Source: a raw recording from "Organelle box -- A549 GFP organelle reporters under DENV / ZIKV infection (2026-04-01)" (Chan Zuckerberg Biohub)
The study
Live human A549 lung adenocarcinoma cells, each well carrying one GFP-tagged organelle marker (SEC61B, TOMM20, EEA1 or CLTA), were imaged in 3D on a spinning-disk confocal, uninfected or infected with Dengue or Zika virus, two wells per condition. The collection allows organelles and cell shape to be compared across conditions.

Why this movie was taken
It is one field of an uninfected control well (D1), a reference for the infected wells; it was not chosen for what it shows. Left: GFP-tagged CLTA, marking clathrin-coated vesicles, as a maximum projection that may not span the whole cell depth (gamma 0.7; the brightest parts can saturate). Right: label-free phase, one plane, reconstructed from brightfield. Scale 0.352 µm per pixel. There are only 4 frames, at 0, 6, 12 and 18 h after the first; filming began a few hours after virus was added to the infected wells. Cells can move, divide or detach unseen between frames. Bleaching, drift and focus are uncorrected. No channel reports infection, and the virtual-stain channels are not shown. Fields of one well may overlap and are not independent replicates.

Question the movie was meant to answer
In uninfected cells, do the distribution and brightness of the CLTA signal, and the number, shape and arrangement of the cells, change over 18 h, and if so how?

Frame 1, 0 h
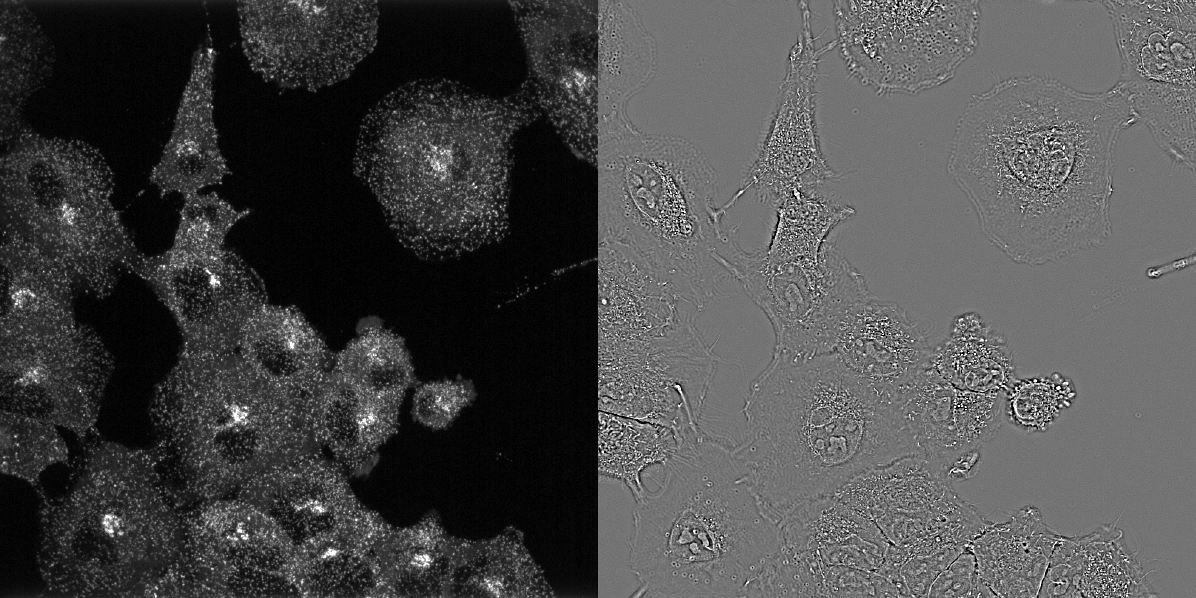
These A549 epithelial cells keep clathrin cycling between free and assembled pools. Three-legged triskelia of heavy and light chains polymerise into coats that bend membrane into vesicles, and uncoating returns them to the cytosol. GFP-CLTA, a light chain, reports all of these pools. The scattered puncta are probably mostly coated pits and vesicles at the plasma membrane, with some on endosomes. The bright cluster beside most nuclei fits clathrin on the trans-Golgi network and nearby endosomes, and the haze between puncta is probably unassembled clathrin, largely excluded from the dark nuclei. In other work, dengue and Zika viruses commonly enter through clathrin-mediated endocytosis (PMC2592694, PMC6500006), though a clathrin-independent route is also reported for dengue (PMC4607419); this uninfected well shows what the system does over 18 h without them.

At the start, trafficking machinery looks intact, with both peripheral puncta and juxtanuclear clusters. The cells form a patchy, subconfluent sheet with open substrate, from broad, flat cells to a tapered one that may be migrating. A small compact cell at the sheet's edge could be newly divided, poorly spread or detaching. It and its upper neighbour carry beaded, puncta-poor protrusions that contain diffuse CLTA but few coats, probably blebs; another protrusion on that edge looks more like a folded ruffle. A thick cell tail reaches in over bare substrate, and a thin line of puncta continues past its tip, probably retraction fibres or membrane left as the tail withdrew.

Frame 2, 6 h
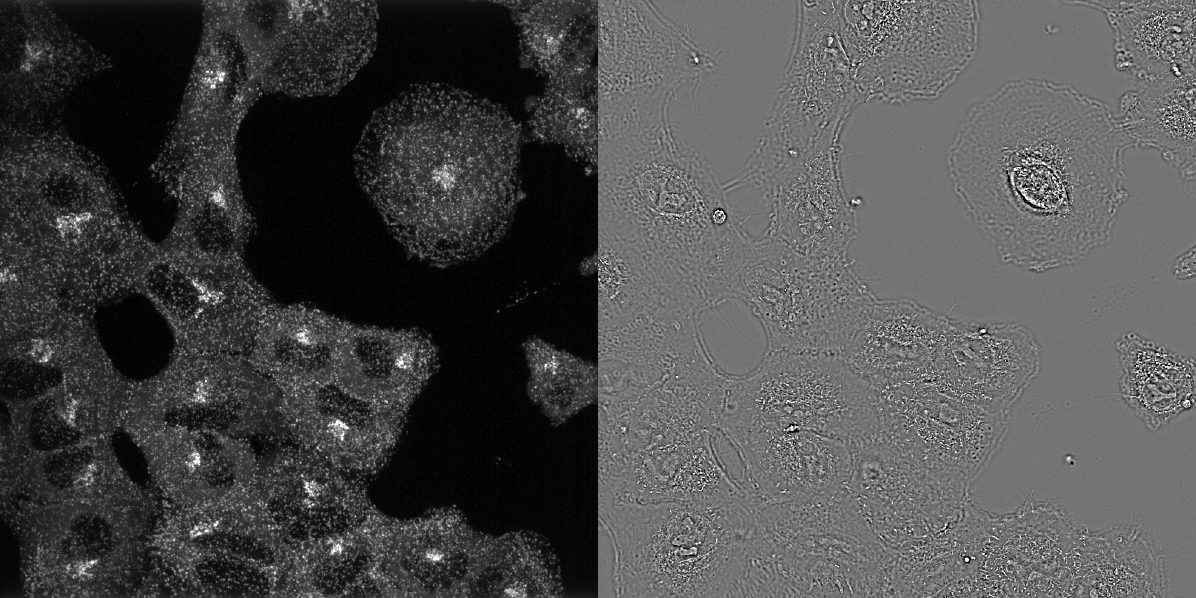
The epithelial sheet is spreading and closing up while its clathrin system keeps the same layout. The rounded cells that bore puncta-poor protrusions have lost them, flattened and joined a continuous front with a thin margin, probably through actin-driven lamellae and new adhesions. Cells now cover about 65% of the field, up from 57%. The largest gap inside the sheet has shrunk from about 1,300 to 560 µm², and the remaining holes have smooth edges, which may reflect tension along the bordering cells. The tapered cell's position now holds a column of cells touching the broad cell above. The disc-shaped cell's wide contact with its neighbour has thinned to narrow strands.

The compact cell has left the sheet's edge. A larger, angular cell lies farther out and could be the same one, spread and migrated, or one that entered the field while the compact cell detached. Where one broad cell lay, two elongated nuclei lie parallel across a boundary, each side with a CLTA cluster; division is the likelier reading, though rearrangement could also explain them.

Juxtanuclear clusters and peripheral puncta persist, so reshaping has not visibly disrupted clathrin organisation. The puncta are about 8% dimmer at unchanged density. The cell tail has withdrawn roughly 14 µm while much of the punctate line stays in place, favouring a membrane trail left on the substrate.

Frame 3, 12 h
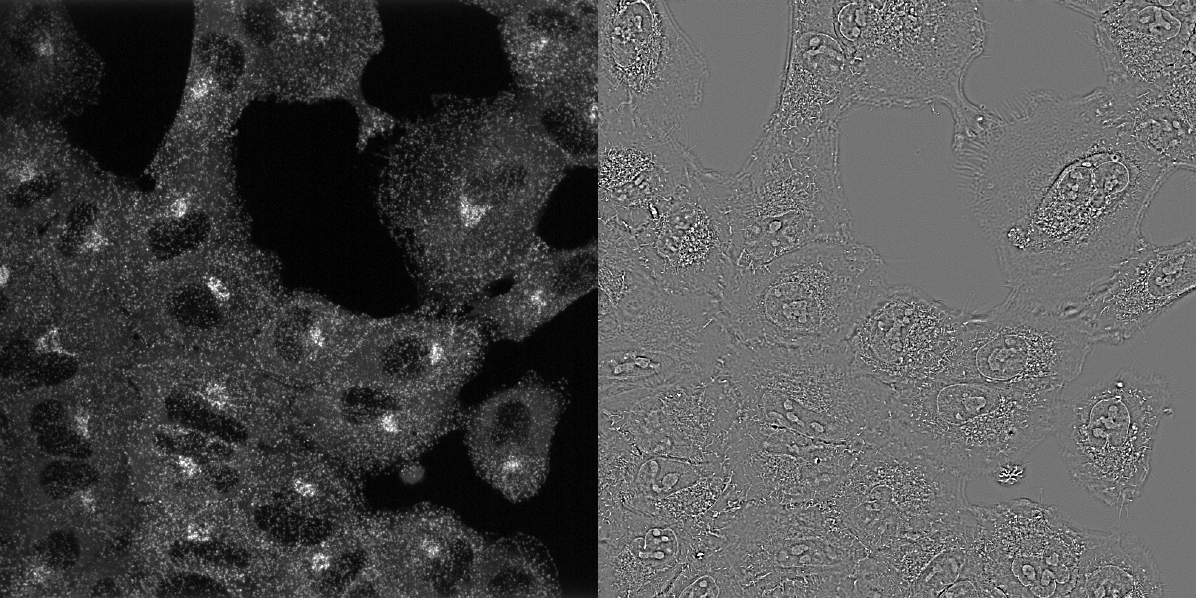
The uninfected sheet is still closing, now by linking outlying cells as well as by filling its interior; cells cover about 77% of the field. Both smooth-edged holes are gone, their borders replaced by continuous cytoplasm. The front has advanced roughly 16 µm outward, and its leading cell keeps its CLTA cluster on the open side of the nucleus, as at 6 h. That fits the Golgi-forward polarity known in other migrating cells (PMC12058119).

The disc-shaped cell, until now joined to one neighbour, has lengthened and meets the sheet and other neighbours. Its free edge has drawn back up to about 10 µm and carries a fringe of fine strands, probably retraction fibres. Two nuclei are now clearly outlined, pressed together beside a single CLTA cluster, so this cell is probably binucleate; at 0 and 6 h the cluster overlay the nuclear region and hid the count. A tapered cell lies where the punctate trail was, hiding or removing it. The angular cell could be this one or the cell below; six-hour gaps cannot settle which. A small, round body with diffuse CLTA and almost no puncta lies at the sheet's edge, perhaps a bleb or a shed fragment.

Clusters and puncta persist at unchanged density. The puncta dim by a further 8% or so while the haze between them does not, so clathrin's layout withstands the remodelling even as its assembled signal weakens slightly.

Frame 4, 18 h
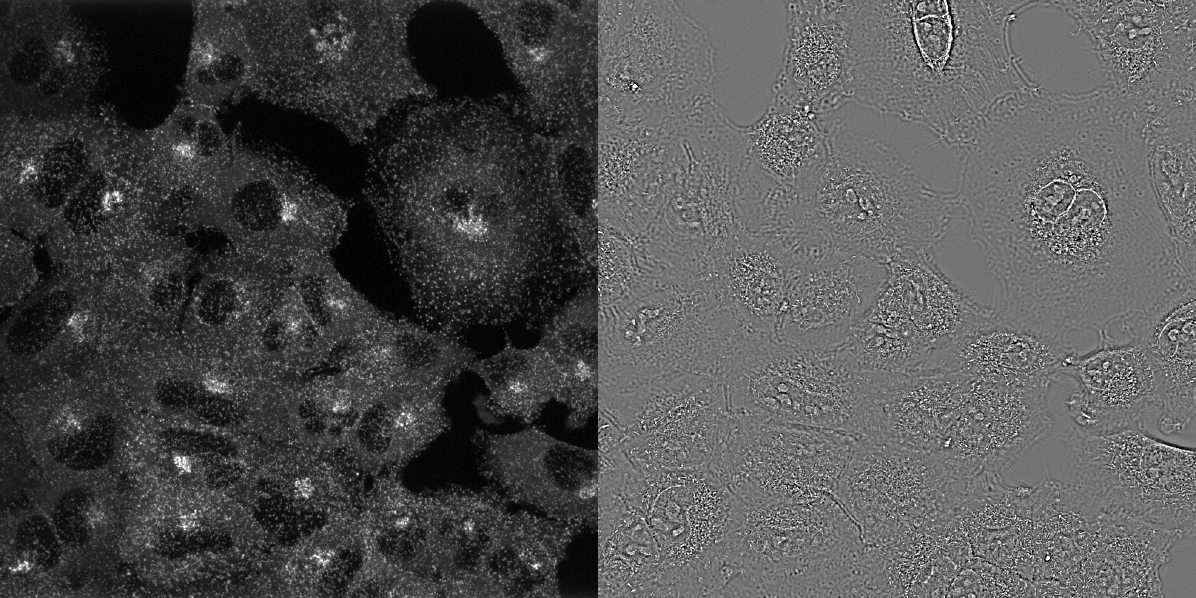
The uninfected cells keep closing the sheet, now covering about 89% of the field, and the population looks denser. The large gap beside the disc-shaped cell has narrowed to a channel, from about 3,300 to 1,500 µm², as the sheet advances and that cell spreads. The cell's fringe of fibres has given way to a broad, round margin, so its earlier shift was not sustained migration. Its two nuclei remain pressed together beside one CLTA cluster, supporting a stable binucleate cell, perhaps from failed cytokinesis. The broad cell above also shows a nuclear outline split by a septum, a second candidate.

Closely paired nuclei deeper in the sheet suggest recent divisions, though rearrangement could also explain them; some small pairs seem to flank a single cluster and could instead be lobed or multiple nuclei of one cell. Narrow slits separate some cells, so packing is still being remodelled. Three cells crowd the region that held the tapered cell and the one below it; division and arrival both remain possible. One carries a puncta-poor crescent with diffuse CLTA, like the protrusions at 0 h, probably a bleb filled with unassembled clathrin.

Some clusters look looser, but juxtanuclear clusters and peripheral puncta persist. Puncta are now nearly a fifth dimmer than at the start, at similar density and with similar haze. Over 18 h, cell arrangement changes far more than clathrin organisation.

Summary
Clathrin in these A549 cells forms a steady, exchanging system: triskelia assemble into coats at the plasma membrane, trans-Golgi network and endosomes, then return to the cytosol. GFP-CLTA shows this as scattered puncta, juxtanuclear clusters and diffuse haze, though the movie cannot show the cycling itself. At 0 h the cells form a patchy sheet with broad, tapered and compact members, covering 57% of the field. By 6 h, blebbing cells at the edge have flattened into a continuous front, and gaps inside the sheet have become smooth-edged holes. By 12 h those holes have closed, the front has advanced about 16 µm and the disc-shaped cell, already joined to one neighbour at 0 h, has lengthened, met the sheet and formed a fringe of probable retraction fibres. By 18 h it is broad and rounded again, and the gap between it and the sheet is reduced to a channel; cells cover 89% of the field. Lamellar spreading, migration and division probably all contribute. The clathrin layout persists throughout, while the puncta dim modestly.

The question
The movie answers partly. Cell arrangement clearly changes: open substrate shrinks, holes form and close, and outlying cells join the sheet (compare 0, 6, 12 and 18 h). More nuclei are visible at 18 h than at 0 h, but division cannot be separated from cells entering the field, and no mitosis was recognised. Individual cells flatten, elongate and re-round. CLTA keeps its peripheral puncta and juxtanuclear clusters in every frame, with some clusters looser at 18 h. Brightness does change slightly: puncta lose about 19% of their contrast over 18 h, at nearly constant density (about 20 to 21 per 100 µm²) and with steady haze, and the brightest parts of clusters fall by a similar amount. The puncta do not broaden, which argues against defocus. The three other uninfected fields examined, from both wells, show the same puncta decline (about 19 to 24%), so it is a baseline trend; bleaching, flattening, or less clathrin per coat could each contribute, and the steady haze makes uniform bleaching alone less likely. A few fields do not establish a cause.

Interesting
1. CLTA puncta stay on bare substrate from 0 to 6 h, in line with a cell tail that withdraws about 14 µm toward the field edge. A migrating cell probably left membrane carrying clathrin, perhaps long-lived adhesive structures. Retraction fibres in another cell type carried integrin αvβ5 but hardly any of the clathrin adaptor AP2 (PMC10920918), so coats here would be unusual. Confidence is moderate for a trail and low for its composition. Image every few minutes with a membrane dye, then stain AP2, integrin αvβ5 and the migrasome marker TSPAN4.

2. The disc-shaped cell has two nuclei pressed together beside one CLTA cluster at 12 and 18 h; at 0 and 6 h the number is unclear. A second broad cell shows a septate nuclear outline at 18 h. Failed cytokinesis or fusion could leave one shared Golgi. Confidence is high for two nuclei in the first cell, moderate in the second, and low for cause. Follow them with nuclear and membrane markers, and stain Golgi and centrosomes.

3. Protrusions at 0 and 18 h, and a small round body at 12 h, contain diffuse CLTA but few puncta. Beaded outlines at 0 h favour blebs that unassembled clathrin enters before coats form; ruffles with few coats, or shed fragments, remain possible. Confidence is low to moderate. Image rapidly with actin and AP2 markers, and inhibit myosin II: loss would favour blebs.

